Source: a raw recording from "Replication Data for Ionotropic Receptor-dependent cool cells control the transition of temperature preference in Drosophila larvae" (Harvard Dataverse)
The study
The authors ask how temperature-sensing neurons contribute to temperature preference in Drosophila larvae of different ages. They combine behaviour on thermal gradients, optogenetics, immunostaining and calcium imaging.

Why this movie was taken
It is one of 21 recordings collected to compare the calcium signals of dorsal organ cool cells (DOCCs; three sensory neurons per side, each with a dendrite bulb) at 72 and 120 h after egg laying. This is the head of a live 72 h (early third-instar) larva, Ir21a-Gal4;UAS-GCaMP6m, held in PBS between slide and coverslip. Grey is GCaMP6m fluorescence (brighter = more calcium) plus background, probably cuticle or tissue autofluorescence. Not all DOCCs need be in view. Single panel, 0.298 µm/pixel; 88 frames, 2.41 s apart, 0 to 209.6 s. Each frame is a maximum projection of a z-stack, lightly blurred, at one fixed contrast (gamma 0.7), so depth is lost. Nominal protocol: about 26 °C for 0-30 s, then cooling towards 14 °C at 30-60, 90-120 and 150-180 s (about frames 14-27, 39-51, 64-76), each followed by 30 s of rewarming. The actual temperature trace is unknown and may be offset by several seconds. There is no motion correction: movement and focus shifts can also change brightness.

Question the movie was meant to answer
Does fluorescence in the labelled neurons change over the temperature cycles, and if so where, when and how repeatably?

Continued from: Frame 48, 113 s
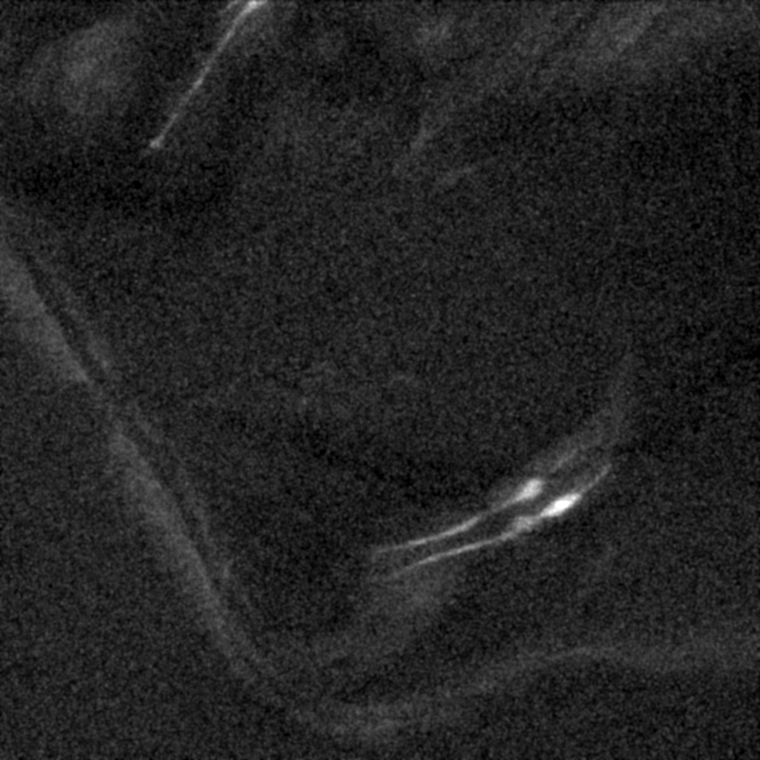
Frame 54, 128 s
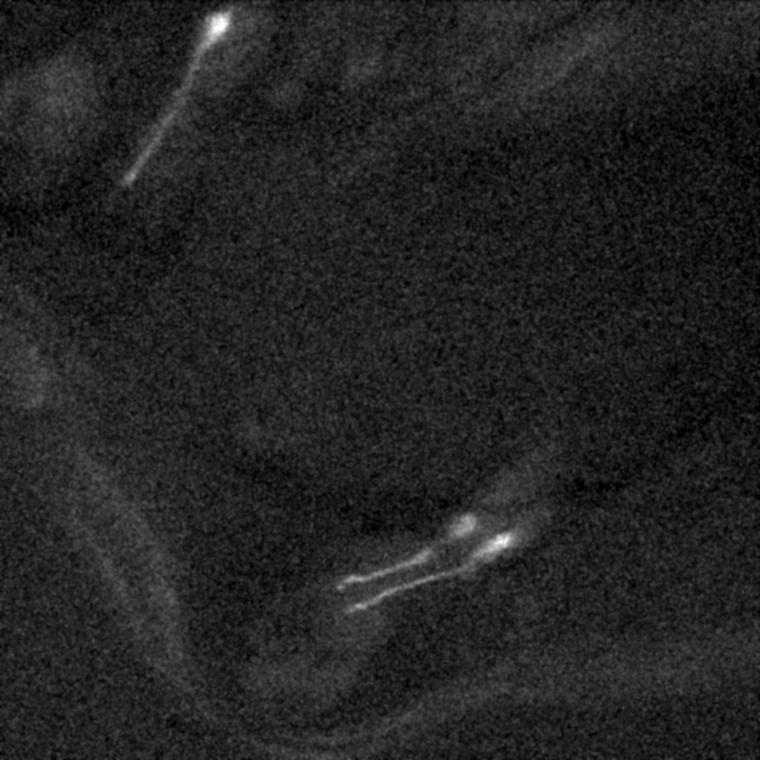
The cool cells keep their second response through the end of the nominal cooling, then start to recover about 5-8 s after rewarming was due. Both near-side cell bodies hold most of their calcium to about 123-125 s. By 128 s the brighter has lost roughly a quarter of its signal and the dimmer well over a third, while the dendrites stay lit. The axon and cuticle also blur, so focus may contribute, but a bright opposite-side cell body dims over the same few seconds even as it comes further into view, which favours a genuine fall. A real temperature that lags the nominal one, with slow GCaMP6m decay, would explain the delay.

From about 120 s the head slides forward, faster after 123 s, carrying both ganglia. Forward movement near the end of both coolings favours a temperature-linked cause, such as thermal drift or a muscle response. It also sharpens small swellings at both near-side dendrite ends, probably the sensory bulbs. The lobe ahead of the brighter cell body is brightest at 120 s and then merges with it as the head advances. Tilt therefore governs when it can be seen as a separate body, but this does not count against a third, late-responding cell.

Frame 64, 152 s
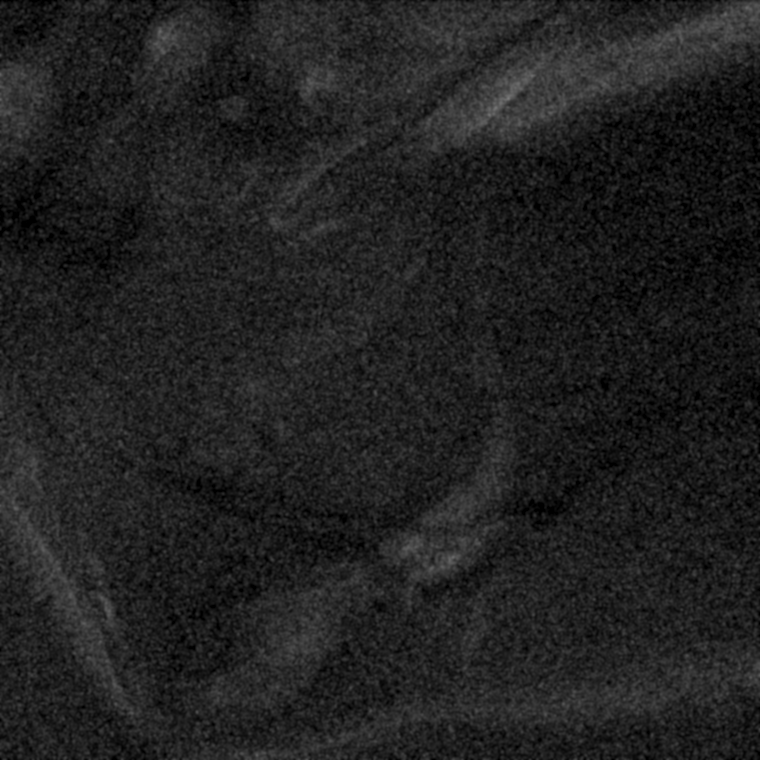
The cool cells complete a second off-response, so their calcium has now risen with cooling and fallen after rewarming in two cycles. The fall is steepest from 128 to about 132 s, passing halfway in the cell bodies at about 129 s, then levels off. The near-side dendrites are almost lost by 140 s, and by 145-152 s both cell bodies barely exceed the surrounding ganglion, again dimmer than at the start. The opposite-side cell and its dendrite fade in step. Meanwhile the ganglion, the band of probable nerve behind it and the head cuticle stay visible or sharpen, so calcium loss explains this far better than defocus.

Warming probably shuts the cold-driven conductances while pumps and exchangers clear calcium, with GCaMP6m unbinding adding to the slow tail. The dendrites pass halfway about 2-3 s after the cell bodies, as they lagged in the first cycle, so the order repeats. It could mean that residual calcium entry persists longer in the sensory endings, although the clearer view of the dendrites may add to it. The head continues forward as the cells go quiet.

At 152 s, about 2 s into the third nominal cooling, no clear on-response has begun, consistent with the lag of several seconds in the second cycle.

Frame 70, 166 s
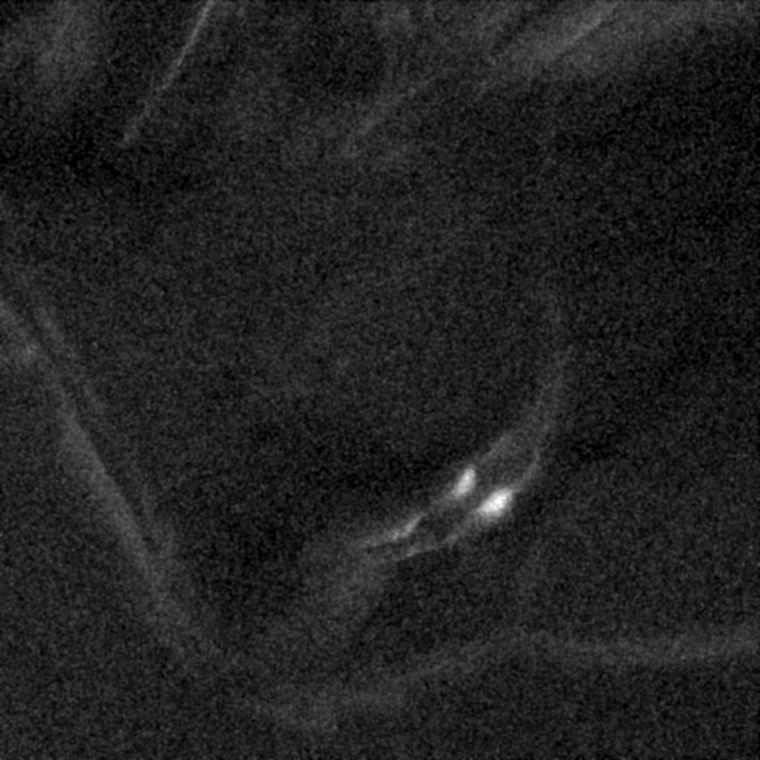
The cool cells switch on for a third time, so their on-response has now followed all three nominal coolings. They stay near their low post-warming level until 157 s. At 159 s one near-side cell body and the start of its axon brighten faintly, and by 161 s both near-side cell bodies, their dendrites and an opposite-side cell are strongly lit. Cuticle and ganglion background barely change, so rapid cold-driven calcium entry explains this far better than focus. The one-frame lead could mean a slightly lower threshold in that cell; its thin dendrite may have been too dim to detect, so soma-first entry is not shown.

Onset comes about 9-11 s after nominal cooling, later than in earlier cycles: the cell bodies pass half-rise at about 30, 98 and 160 s, so onsets are some 68 and then 63 s apart. A uniformly slower temperature cycle does not explain this, because the first two falls were only about 56 s apart. A cooling phase that reaches the cells' effective threshold later each time, or a slower neuronal response, fits better.

Between 164 and 166 s the head pulls back sharply, by more than 20 µm, carrying the opposite cell body out of view. The kink along the dimmer near-side cell's dendrite stays continuous with it, and no separate third cell body is visible yet.

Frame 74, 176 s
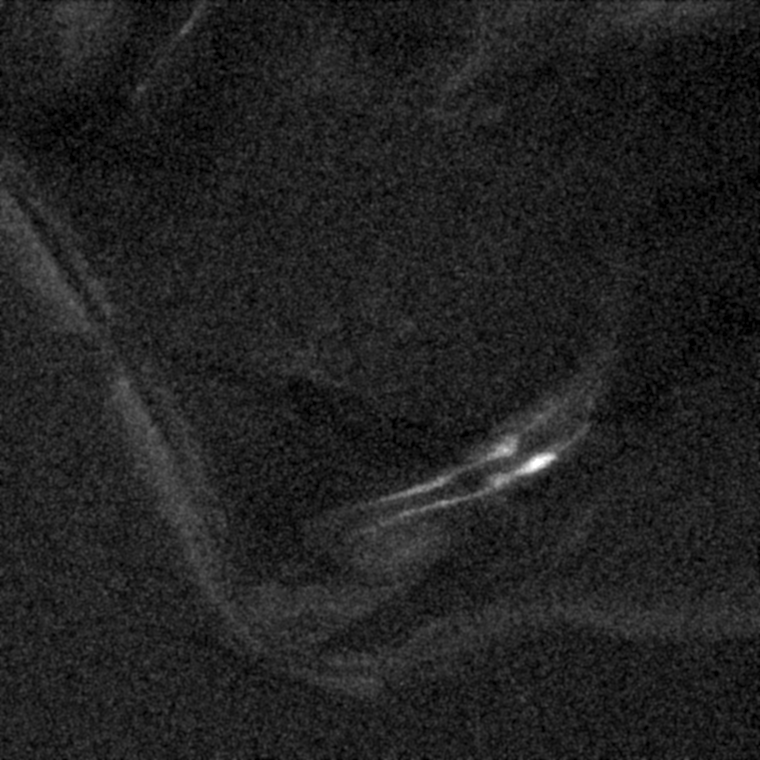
The cool cells sustain their third response about 26 s into the nominal cooling and 15-17 s after its onset. Both near-side cell bodies, their dendrites and the opposite-side dendrite stay well above rest, so cold-driven calcium entry is probably still offsetting removal. The dendrites sharpen by 169 s while the cell bodies do not brighten, which suggests better focus rather than renewed entry. The dimmer cell body fades somewhat at 176 s, but its neighbour stays bright and the head has just moved, so this is not a convincing off-response.

Between 173 and 176 s the larva's head pulls back sharply, carrying both sides' neurons and straightening the dimmer cell's dendrite. The swelling there largely smooths out, so it was probably a bend rather than a third cell. A lobe again separates just ahead of the brighter cell body, about 17 s after the response began, as it did 12-14 s after onset in both earlier coolings. Its recurrence, forward position and lateness make a third, slower cool cell probable, like the anterior B-type cell of other work (PMC11459462). Since it again coincides with rearward movement, this movie alone cannot say how much of the delay is neuronal and how much is tilt.

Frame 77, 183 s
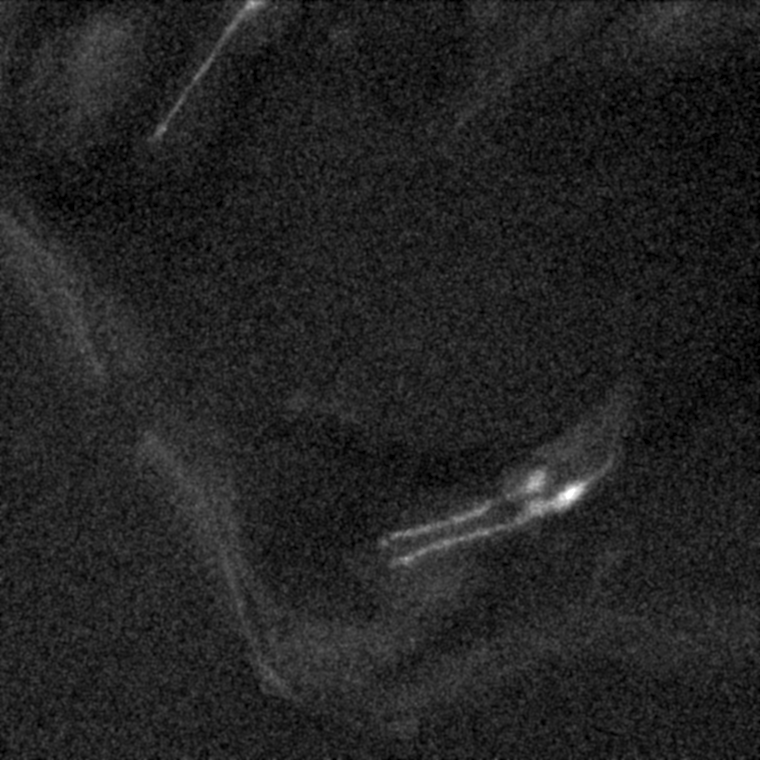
The cool cells keep their third response through the end of the nominal cooling, with no clear off-response at 183 s, about 3 s after rewarming was due. Calcium stays high in both near-side cell bodies, their dendrites and one axon. Earlier falls became visible only about 30-40 s after onset, and this response began about 22-24 s ago, so persistence is expected. The dimmer cell's proximal dendrite weakens, but its far end sharpens while the cuticle blurs, so a tilt is likelier than local recovery.

The tilt exposes a small bead at each near-side dendrite end, probably the sensory bulbs or swellings just below them. The larva's head first draws back a further 11 µm or so by 178 s, then shifts about 9 µm toward the near side and slightly forward, carrying both sets of neurons. The opposite-side dendrite comes further into view with its bright base, so that side is also still active. The lobe ahead of the brighter near-side cell stays distinct throughout and is brightest at 181 s, which favours a real structure, probably the third cool cell.

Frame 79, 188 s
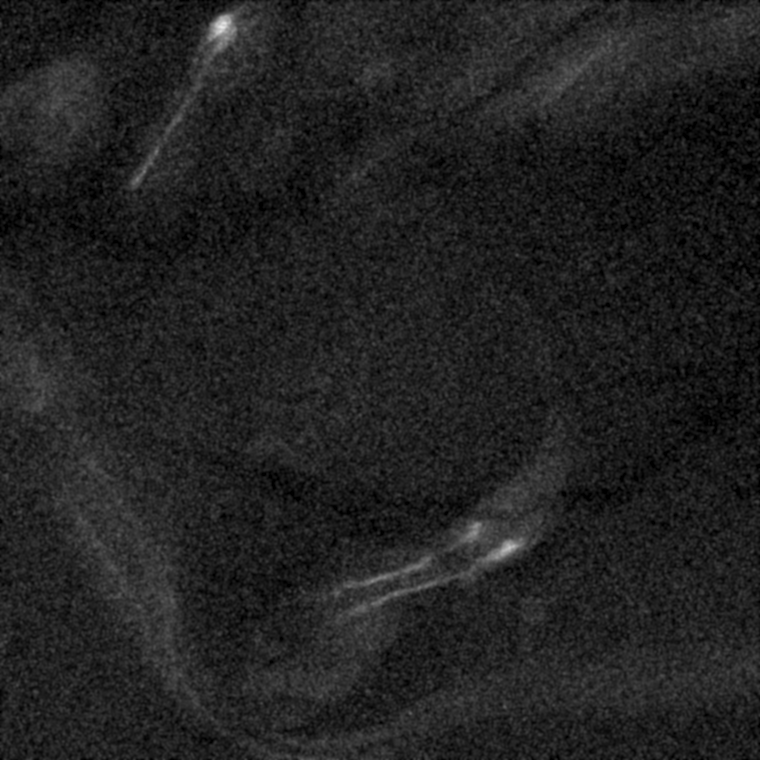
The near-side cool cells begin their third off-response, about 6-8 s after rewarming was due and 27-29 s after this response began. The axon fades from view by 186 s, and by 188 s both cell bodies have lost more than half of their response, as expected if warming is closing the cold-driven conductances and calcium is being cleared. The dendrites fall less, as in the earlier recoveries. The timing matches the early dimming of the second cycle. The dendrite ends blur and the head is moving, so focus adds to the loss but is unlikely to cause most of it. All these cells remain above rest.

The larva's head slides forward and toward the near side, carrying both ganglia. Two opposite-side cell bodies appear at 186 s, and one is still bright at 188 s although its signal is already falling as it comes further into view, so recovery has probably begun on that side too. Forward movement has now accompanied the end of all three coolings, strengthening a temperature-linked cause. The lobe ahead of the brighter near-side cell disappears with this movement, so its loss cannot be used to time recovery in the probable third cell.

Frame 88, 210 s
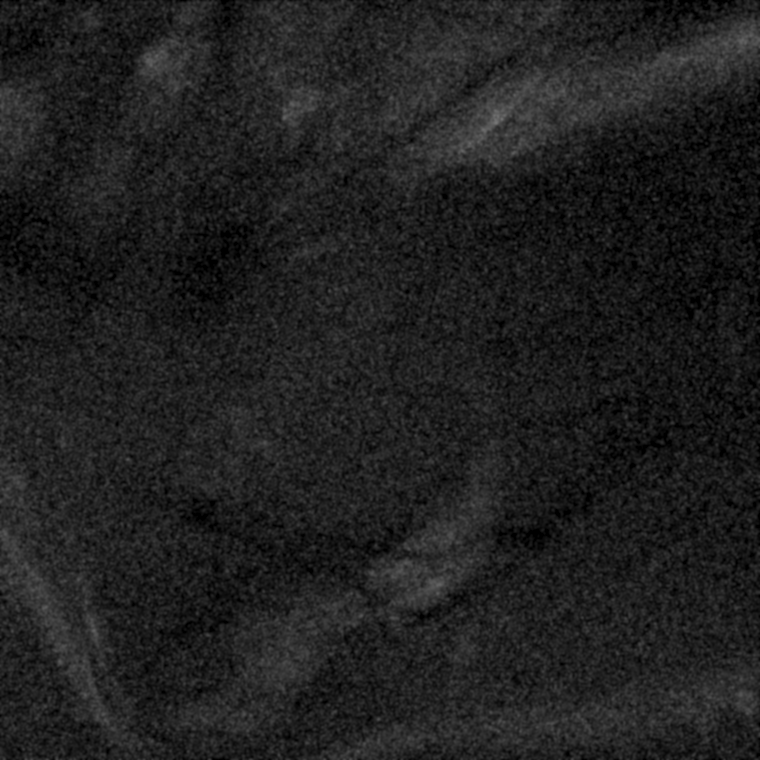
The cool cells complete their third off-response, so their calcium has now risen and fallen with all three nominal cycles. The drop is steepest in the first seconds after 188 s, then slows, and the dendrites pass halfway at about 190 s, some 3 s after the cell bodies. The near-side dendrites are almost lost by 198 s, and from 202 s both cell bodies barely exceed the surrounding ganglion. The opposite-side cell fades in parallel, its dendrite nearly gone by 195 s. Ganglion and nerve background persist and the cuticle sharpens, so defocus alone is a poor explanation. As before, warming probably removes the cold-driven current while calcium clearance and slow GCaMP6m unbinding shape the tail.

The head slides forward as the cells quieten, then nearly stops after about 202 s. The cells end clearly dimmer than at the start, as they did after both earlier responses; warming-induced suppression fits, with some bleaching possible. The on-off order repeats, but the time between half-rise and half-fall shortens from about 43 to 31 to 27 s, and the dimmer cell's peak also declines from cycle to cycle. Movement prevents a secure comparison of response sizes, and the third near-side cell is probable rather than proven.

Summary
Dorsal organ cool cells turn falling temperature into depolarisation. In other work this requires Ir21a, Ir25a and Ir93a; the resulting calcium entry raises GCaMP6m fluorescence. Here, two near-side cell bodies rest at modest calcium until about 29 s. They then switch on together with their forward dendrites, and rearward axons become visible. They stay active until about 67-70 s and reach their lowest level by 89-94 s. The response returns at 96-99 s, begins to fall around 125-128 s and is nearly gone by 140-152 s. A third rise at 159-161 s holds until about 183-186 s and fades by 198-202 s. Opposite-side cells broadly follow when in view. Each rise takes a few seconds and each fall much longer, probably because cold-driven entry is fast whereas calcium clearance and GCaMP6m unbinding are slow. In all three recoveries the dendrites pass halfway about 2-4 s after the cell bodies. The head also shifts repeatedly, carrying both ganglia and changing focus.

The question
Yes, the fluorescence changes, and the movie answers clearly that it does so in all three cycles. The near-side cell bodies and dendrites rise around frames 13-14, 41-43 and 67-69, pass half-rise at about 30, 98 and 160 s, and the cell bodies pass half-fall at about 73, 129 and 187 s (frames 31-32, 54-55 and 78-79). The 94, 152 and 210 s frames show the lowest calcium, 0 s a slightly higher resting level; 51, 99 and 166 s show high calcium. Cuticle and ganglion background do not follow this pattern, so defocus alone cannot explain it. It answers only partly how repeatable the responses are. The on-off order repeats, and the dimmer cell's peak falls by about a fifth and then by more than a third relative to the first cycle, but movement and possible bleaching prevent secure comparison, and the brighter cell exceeds the display range, chiefly in the first response. Without a temperature trace, exact latency and threshold are unknown. A third near-side cell is probable; bulb-specific responses remain unresolved.

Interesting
1. The active period, from half-rise to half-fall, shortens from about 43 to 31 to 27 s: onset moves later relative to nominal cooling (about 0, 8 and 10 s) while the fall moves earlier relative to nominal rewarming (about 13, 9 and 7 s). Three other 72 h larvae recorded in the same way show nearly the same timing, so this animal's movement is not the cause. A changing thermal waveform or adaptation is possible. The trend is sure, its cause unsure. Test: record temperature beside the head and vary rest between coolings.

2. A lobe just ahead of the brighter cell body separates about 12-17 s after each onset. In other work the most anterior cool cell is a slower B-type (PMC11459462), and in other larvae, one of which moved little, a third anterior cell lights several seconds after the first two. A late third cool cell is therefore probable, though rearward tilt here blurs its timing. Test: image with motion correction in full depth.

3. Near-side cells are dimmer between responses than at the start, already by 89-94 s, and three other larvae also dip below their starting level. Since the loss at rest is proportionally larger than the loss of peak response, bleaching alone seems unlikely; warming may suppress tonic calcium. Confidence is moderate. Test: co-express a calcium-insensitive red reporter and use steady-temperature controls.

4. The head tends to be drawn back during cooling and slides forward around rewarming. This could be a cold-evoked motor response or thermal drift. The association is fairly sure, its cause unsure. Test: repeat with dead larvae, fixed beads and Ir21a mutants.

